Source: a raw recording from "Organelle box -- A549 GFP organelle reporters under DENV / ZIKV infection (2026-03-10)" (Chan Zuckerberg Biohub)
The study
Live human lung adenocarcinoma A549 cells, each well carrying one GFP-tagged organelle marker, were imaged in 3D every 6 h on a spinning-disk confocal, with Dengue virus, with Zika virus, or uninfected (two wells). The collection allows organelle markers and label-free cell appearance to be compared between conditions.

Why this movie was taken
It is one of 16 fields of the Zika well (D4) with this marker, not chosen for what it shows. Left panel: GFP-tagged SLC3A2, a plasma membrane marker, as the archive's maximum projection, which may not span the cells' whole depth (gamma 0.7; brightest parts can saturate). Right panel: the same field in label-free phase, one plane, reconstructed from brightfield. 0.353 µm per pixel. Four frames, at 0, 6, 12 and 18 h after the first; filming began a few hours after virus was added, exact delay and dose not given. No channel reports which cells are infected. Cells can move, divide or detach unseen between frames. Bleaching, drift and focus are uncorrected. Fields of one well may overlap and are not independent replicates.

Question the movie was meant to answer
Over 18 h in a Zika-infected well, do the SLC3A2 signal, cell shape, cell number or phase appearance change, and if so, how, compared with uninfected wells?

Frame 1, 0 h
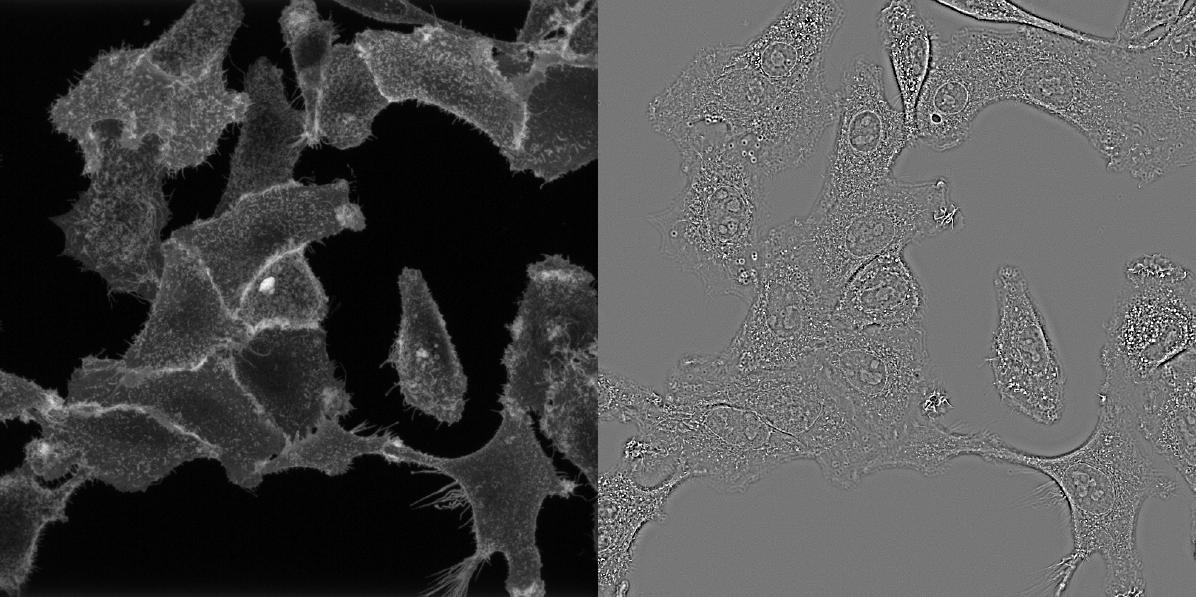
SLC3A2 (CD98 heavy chain) is a single-pass glycoprotein that partners with light chains such as LAT1 or xCT to carry amino acids across the plasma membrane, and it also binds β1 integrins [PMC10562705]. Its GFP tag therefore reports both the cell surface and the protein's traffic through endosomes. Zika virus, as known from other work, enters by endocytosis and replicates on remodelled ER. Any effect on this marker would probably be indirect, through altered synthesis, trafficking, adhesion or cell death.

At this early time most A549 cells look healthy: they form flat, well-spread islands with open substrate between them, and phase shows intact nuclei with clear nucleoli. The exception is a cell in the right-hand group, already packed with coarse granules around a still visible nucleus, so its stress or vacuolation predates filming. SLC3A2 covers the cells' surfaces as dots and short curved ridges, probably microvilli and small folds, and is brightest where neighbours meet, where two membranes overlap or stand upright. Ruffle-like patches mark some free edges, and one stretched cell trails long fibres, probably retraction fibres left as its edge withdrew. The isolated cell holds a small cluster and tiny rings of marker, plausibly endosomes; a compact bright body in one island cell could be an internal store or a membrane fold. Expression varies between cells, but nothing here identifies which are infected, so this is an early post-exposure baseline, not an uninfected one.

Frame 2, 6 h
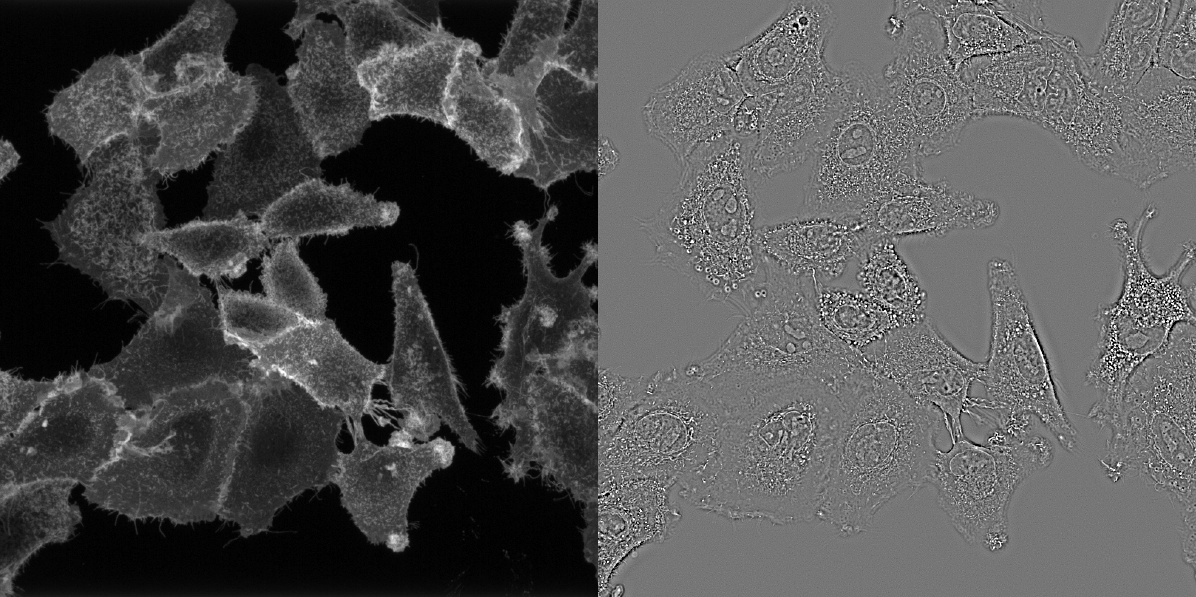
Several A549 cells have probably divided while the rest stayed motile and attached. In the upper right group, one broad cell with a single nucleus has become two cells of similar marker brightness, their nuclei lying close on either side of a new SLC3A2-rich border. The upper left sheet also gains a border, although its two nuclei are harder to see. Near the island's centre, broad cells have given way to compact, similar-sized neighbours in two pairs, one with microvillus-fringed margins and granular cytoplasm, plausibly daughters still respreading. Nuclei in view rise by eye from about 21 to about 27, though edge crossings blur the count and no mitosis was caught. The bright rims of the compact cells probably reflect taller, steeper membrane rather than more protein.

The probable isolated cell has lengthened, and its lower end now nearly meets a cell with ruffle-like patches at its corners. Thin fibres nearby suggest cells pulling apart while still tethered. The stretched cell has left its earlier position, where faint marker-positive specks and streaks remain across its old footprint, probably membrane left on the substrate as it withdrew.

SLC3A2 remains mainly at the surface, with only small internal clusters. At the right, the cell that was already granular at 0 h has drawn in and branched but keeps a visible nucleus, so it is probably contracting under continuing stress. There is no widespread rounding or loss, and nothing here specifically indicates Zika.

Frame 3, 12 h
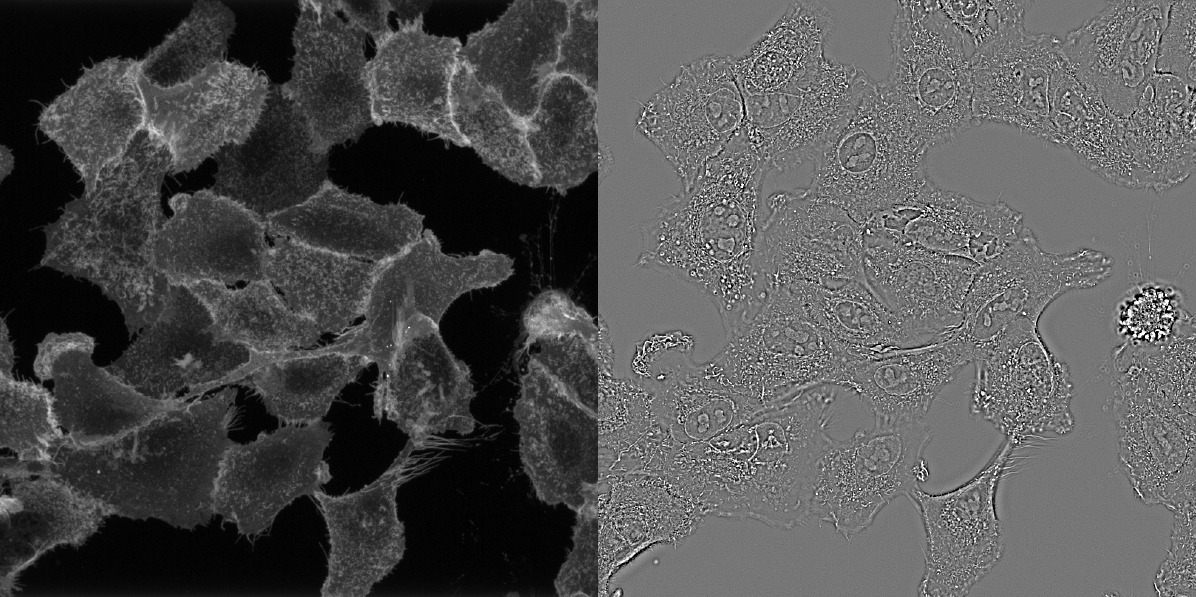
The A549 cells have respread and knitted into a more continuous island. Where compact cells stood at 6 h, broader, flatter cells now meet, and their SLC3A2 rims are less prominent. This supports the earlier reading that those bright rims reflected steep membrane rather than extra protein. The probable daughters in the upper right still share their marker-rich border, and in the upper left a nucleus is now clear on each side of the new one, which strengthens the case for division.

Traction is still strong. One cell reaches into open substrate while a long, thin process stretches back across its neighbours, and the lowest cell remains tethered to the cell above by a drawn-out bridge and a fan of fibres, probably left as its edge retracted.

The granular, branched cell at the right has probably rounded up. A coarsely granular ball now occupies its place, with beaded SLC3A2-positive strands above and beside it where its arms and edge had been. Its bubbly texture, building on granularity present since 0 h, suggests dying; no chromosome plate is visible, so mitotic rounding is less likely but not excluded. This one cell cannot be tied to Zika. Most other cells keep visible nuclei and mainly surface SLC3A2, so there is no field-wide cytopathic change.

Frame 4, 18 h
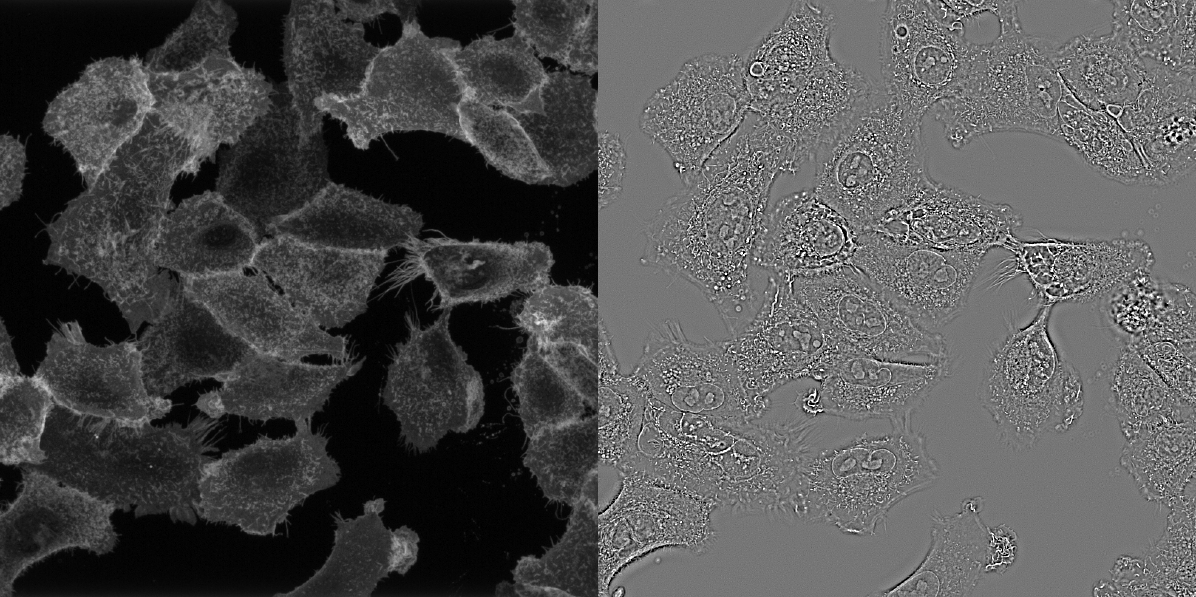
The A549 cells are still crawling apart and re-forming contacts. The cell that reached into open substrate at 12 h has probably pulled free of the island: its long rear process is gone, a fan of SLC3A2-positive retraction fibres marks its trailing side, and its front meets the right-hand group. The cell below has rotated or reshaped but stays joined to it by a narrow neck. The lowest cell's bridge has parted and it has moved away.

The beaded strands left around the granular ball have mostly broken up. Marker-positive rings and dots about 1.5 to 3 µm across now lie close to where those strands ran, so they probably formed from them, as migrasomes or as fragments of a dying cell's fibres. In other cells, migrasomes swell on retraction fibres, stay held by β1-containing integrins, and detach when the fibres break [PMC5674152].

The granular ball has become looser in phase, while SLC3A2 there outlines a flatter, microvillus-covered surface. It may be respreading, or a neighbour may be covering or engulfing its remains, so death is less certain than at 12 h. A second granular cluster lies at the far upper right.

Most cells stay attached with mainly surface SLC3A2. No clear Zika effect emerges by 18 h, but infection is unmarked.

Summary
SLC3A2 carries its amino-acid-transporter partners to the cell surface and links to β1 integrins. In these A549 cells the tag mainly outlines microvilli, folds, contacts and trailing fibres. At 0 h the cells formed spread islands joined at marker-rich borders, and one cell in the right-hand group was already coarsely granular. By 6 h several cells had probably divided unseen: most clearly, one broad cell with a single nucleus became two cells across a new border, and compact pairs occupied the island's centre. Other cells stretched and pulled apart. By 12 h the centre held broader cells with softer rims, which suggests that membrane shape, rather than protein amount, sets much of the border brightness. The granular cell had rounded into a ball, leaving beaded strands. By 18 h one reaching cell had probably left the island, trailing retraction fibres, the lowest cell's bridge had parted, and small rings and dots had replaced most of the strands. The ball had loosened beneath or beside marker-covered membrane. Throughout, adhesion and contraction kept remodelling the contacts, while most cells stayed attached and intact.

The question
Partly. SLC3A2 stays mainly at the surface, with no internal build-up. Its mean brightness over cell-covered area ends about 9% below 0 h here and 2% below in two other fields of this Zika well, against 1 to 11% above in three uninfected fields from two wells. Covered area grows from 52 to 61% here, having peaked at 63% at 12 h, a relative gain of 16% (31 to 35% in the other Zika fields, 39 to 55% in the uninfected ones). These differences hint at slower growth and slight marker loss in the Zika well. They come from a few fields of one infected well, with different densities, and cannot be assigned to the virus. Nuclei rise by eye from about 21 to 27 by 6 h and then hold near 27 or 28, so there is no net loss, though edge crossings limit the count. Cell shape changes strongly, but migration, division and respreading explain it, and the uninfected cells reshape too. Most cells keep a similar phase appearance. The granular cell predates filming, and a rounded cell breaking up also appears in an uninfected field, so such cells are not specific to Zika. In other work, low-dose Zika did not reduce the confluency of wild-type A549 cells over six days [PMC7349056], so little visible damage by 18 h does not exclude infection.

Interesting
1. Moving cells leave SLC3A2-positive specks that stay in place from 6 to 18 h, and the granular cell's strands seem to give way to rings and dots about 1.5 to 3 µm across by 18 h. They could be migrasomes that shed transporter and integrin-linked membrane, or fragments from a dying cell. Shedding is fairly likely; migrasome identity is a guess. Test with TSPAN4 labelling, minute-scale imaging and matched controls.

2. The cell at the left of the island keeps long, winding surface ridges from 0 to 18 h while others look dotted. A nearby cell, already dim at 0 h, loses about half its marker brightness by 18 h, while the ridged cell does not fade. Spreading that thins the membrane signal, or falling expression, could explain it; infection is only one possibility. The fading is fairly certain; its cause is unknown. Test with actin and total-membrane labels, cell tracking, then Zika envelope staining.

3. The granular cell's remains or respreading body seem to be covered by SLC3A2-rich membrane at 18 h. Engulfment by a neighbour is possible but weakly supported. Test with frequent 3D imaging, differently labelled neighbours, and caspase, annexin V and viral-antigen markers.

